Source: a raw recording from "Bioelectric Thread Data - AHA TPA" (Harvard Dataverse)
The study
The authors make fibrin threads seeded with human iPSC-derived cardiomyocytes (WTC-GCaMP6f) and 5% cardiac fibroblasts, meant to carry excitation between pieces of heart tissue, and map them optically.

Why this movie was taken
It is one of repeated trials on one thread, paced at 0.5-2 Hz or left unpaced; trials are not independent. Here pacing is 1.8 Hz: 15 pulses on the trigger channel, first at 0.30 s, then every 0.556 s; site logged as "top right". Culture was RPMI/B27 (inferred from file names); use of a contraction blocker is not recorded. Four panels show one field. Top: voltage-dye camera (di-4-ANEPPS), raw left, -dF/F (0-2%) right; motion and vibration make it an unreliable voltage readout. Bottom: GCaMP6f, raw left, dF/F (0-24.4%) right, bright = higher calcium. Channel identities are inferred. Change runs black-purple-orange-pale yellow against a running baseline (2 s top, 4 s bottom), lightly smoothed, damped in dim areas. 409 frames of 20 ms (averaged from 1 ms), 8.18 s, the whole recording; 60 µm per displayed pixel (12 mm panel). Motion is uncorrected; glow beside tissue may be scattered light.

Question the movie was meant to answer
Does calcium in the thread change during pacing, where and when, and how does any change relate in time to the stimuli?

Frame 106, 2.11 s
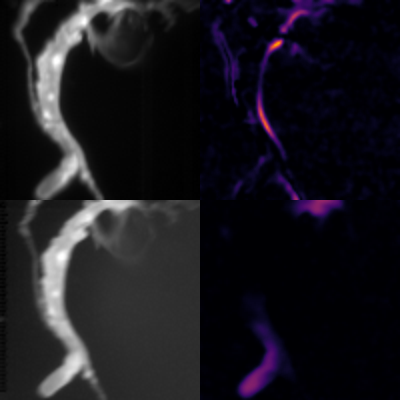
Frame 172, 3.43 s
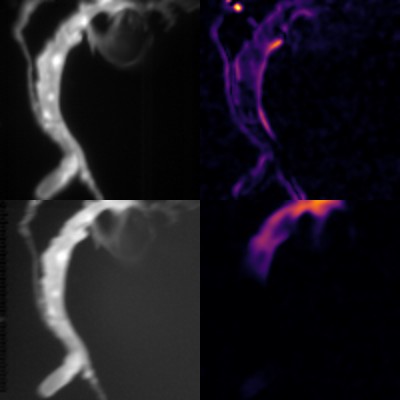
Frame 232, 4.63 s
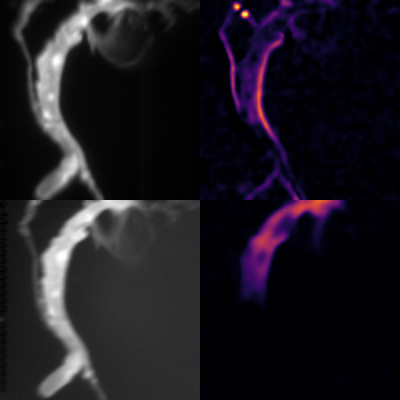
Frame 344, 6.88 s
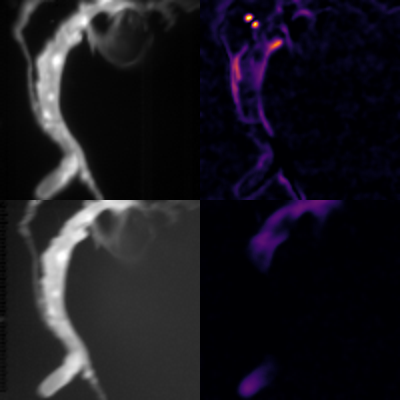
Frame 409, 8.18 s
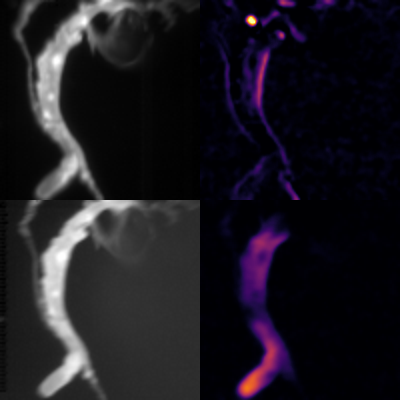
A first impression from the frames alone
Wenckebach-like cycle with the dropped beat failing inside the thread, not at the stimulus. Seen: pulse-to-junction delay grows from about 0.60 to 0.80 to 0.92 s. The next pacing-side response (from about 6.03 s, still present at 6.30 s) then dies in the upper curve, leaving only a faint remnant there at 6.54 s, and the following wave conducts faster. The seventh wave enters mid-thread while calcium there is still raised from the sixth (6.07 s). Known: lengthening delay followed by a dropped beat is typical of tissue excited before full recovery. Inference: the upper curve has the longest recovery or lowest safety factor, and so sets the maximum rate of this engineered cable. The earlier notes record that two other 1.8 Hz trials also drop a beat there, so a fixed weak site is likely.

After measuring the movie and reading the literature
One early beat dies inside the thread
In all three recordings of one lab-grown heart-muscle thread paced at 1.8 beats per second, a single beat that arrived too soon after its predecessor died about 3.5-4 mm along, and all 23 later beats that could be followed passed the same place; why that place fails is not known.

Not tested: voltage could not be read, and no recording paces from the other end, delivers a controlled early pulse or shows the cells. Cause is therefore inferred; the events below are seen.

The first reader was right about what happens. In the 1.8 Hz trial the thread first answers every second pulse, and from 4.7 s every pulse. Time to the junction grows from 0.58 to 0.81 to 0.93 s. The next wave crosses 1.8 and 3.0 mm and fades to nothing by about 4 mm, while the part beyond is still relaxing. The following wave crosses quickly.

One beat is lost at this place in 3 of 3 trials at 1.8 Hz and in none of 13 at 1.6 Hz. The switch from 2:1 to 1:1 is seen in two of the three, where the sequence repeats to within about 20 ms; the third starts after any such switch. All are one thread.

The reason needs changing. Most of the first lengthening (0.165 of 0.23 s) is already present at the first visible tissue. The lost beat is also early, following its predecessor by 0.465 s instead of 0.556 s. Time since the tissue beyond last fired separates 3 of 3 lost beats (0.35-0.39 s) from 52 of 52 measured conducted beats (at least 0.416 s), and it does so for all 12 choices of sites and onset definition. The gap is narrow, 31-54 ms, and was found after the fact. In the two trials showing the switch, the next wave reaches 3.0 mm just as soon after the last yet crosses, because the tissue beyond has rested.

The curve does not set the thread's maximum rate. After the loss, 23 of 23 beats that can be followed cross at 1.8 Hz, and at 1.9 Hz every second pulse already fails at the first visible tissue. Whether the switch was spontaneous or caused by the stimulator is unknown.

Why here remains open. The calcium-active strand widens from about 0.5 to 1.35 mm at the block, but the raw tissue widens only from about 1.0 to 1.3 mm. The stretch is slow, but one at 9.6-10.2 mm is slower and never blocks. The single retrograde beat cannot separate geometry from a local defect.

Averaging to 20 ms or blurring could shift times by roughly 10 ms but could not remove a beat from 10 mm of tissue.

The nearest paper opened, PMC6610482, shows rate-dependent block near a narrow-to-wide step in human stem-cell heart sheets. What is left is a modest new case: one thread, one transient lost beat at a fixed place. The record does not mention it, and no paper by the authors was found. Early pulses from both ends, with motion blocked, would decide.

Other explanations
1. Local defect (long recovery, poor coupling, fibroblasts) rather than geometry: about 40% as main reason for the site.
For: 3.0-3.6 mm is the slowest 0.6 mm step in the upper 9 mm (38 ms rested, 61 ms at 1.8 Hz 1:1); slow in the retrograde beat too (3.0-4.2 mm, 0.059 s).
Against: the slowest step of the whole thread is 9.6-10.2 mm (53 and 86 ms), slows by the same fraction and never blocks. Slowness alone does not mark the weak site.

2. Widening (source-sink mismatch): about 40%.
For: calcium-active width goes from 0.45-0.57 mm (3.0-3.6 mm) to about 1.35 mm at 4.2 mm in 5 of 5 paced movies (same tissue).
Against: raw tissue width rises only from 0.93-1.02 to 1.32 mm; a side strand may inflate the 4.2 mm value; nearer than 2.4 mm the profile is unreliable (checks disagree, edge of field). The retrograde beat shows no clear direction dependence.

3. Fatigue within the curve alone (classic Wenckebach): about 20%.
For: delay lengthens 0.07, 0.09, 0.125 s, block, then 0.08 s.
Against: delays of 0.10-0.13 s are later sustained; most of the first lengthening is upstream; the lost beat is early.

4. Calcium failure without electrical failure: about 8%. Against: everything distal misses the beat, and the next wave crosses fast.

5. Stimulus strength or contact changed at the switch. Not excluded; would explain the entry latency, not the distal failure.

6. Motion, scattered light, baseline, averaging: under 3%. Raw traces and 2D maps agree in three movies.

7. The curve sets the maximum rate. Not supported (23 of 23 cross at 1.8 Hz; 1.9 Hz already 2:1 upstream).

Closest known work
- PMC6610482 (nearest; opened at passages). Atrial-like human iPSC cardiomyocyte sheets with a narrow-to-wide transition show conduction delay, regional block and 2:1 block distal to the transition as pacing rises (effect in the table from 5.5 Hz); 30% fibroblasts lower the failing rate. Same: human iPSC muscle, rate-dependent failure near a widening. Differs: patterned 2D sheet, higher rates, no single lost beat after a 2:1 to 1:1 switch in the passages read. It cites earlier rat-cell expansion work.
- PMC5874259 (opened at passages). Review: block where thin infarct border muscle becomes thick, at short intervals. Same principle, different tissue.
- PMC4935945 (opened at passages). Simulation of 2:1 block, called Wenckebach, at a region of longer refractoriness. Theory only.
- PMC4585316 (opened at passages). Stem-cell cardiomyocyte strands: slow, uneven conduction, no block.
- PMC5832261 (abstract only). Memory and hysteresis of action potential duration in simulation.

Left as new: one thread, one lost beat per recording at a fixed place, with a recovery interval that separates failure from success.

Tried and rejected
- Voltage camera ROI averages: slow, motion-like swings with no usable upstroke.
- A small response to failing pulses upstream: none in tissue at x=100-140 px along the top edge; dim tissue further right is too noisy to say.
- Direction dependence from 003: 3.0-4.2 mm takes 0.059 s retrograde and 0.072 s antegrade, but most segments are faster in that one beat, so no asymmetry is claimed.
- Steepest-rise timing gave erratic segment times in 003 (replaced by 30% rise) and a few double detections in the threshold check (near 0 s in 017, 020 and 021; 0.16-0.18 s in 023). These are detector artefacts: the same 023 wave is conducted, and they vanish with the 30% and 50% rise definitions.
- 'The block site is the slowest place in the thread': wrong, 9.6-10.2 mm is slower.
- Width at 6.0 mm is spoiled by a saturated bright spot; widths nearer than 2.4 mm differ between checks and are not used.

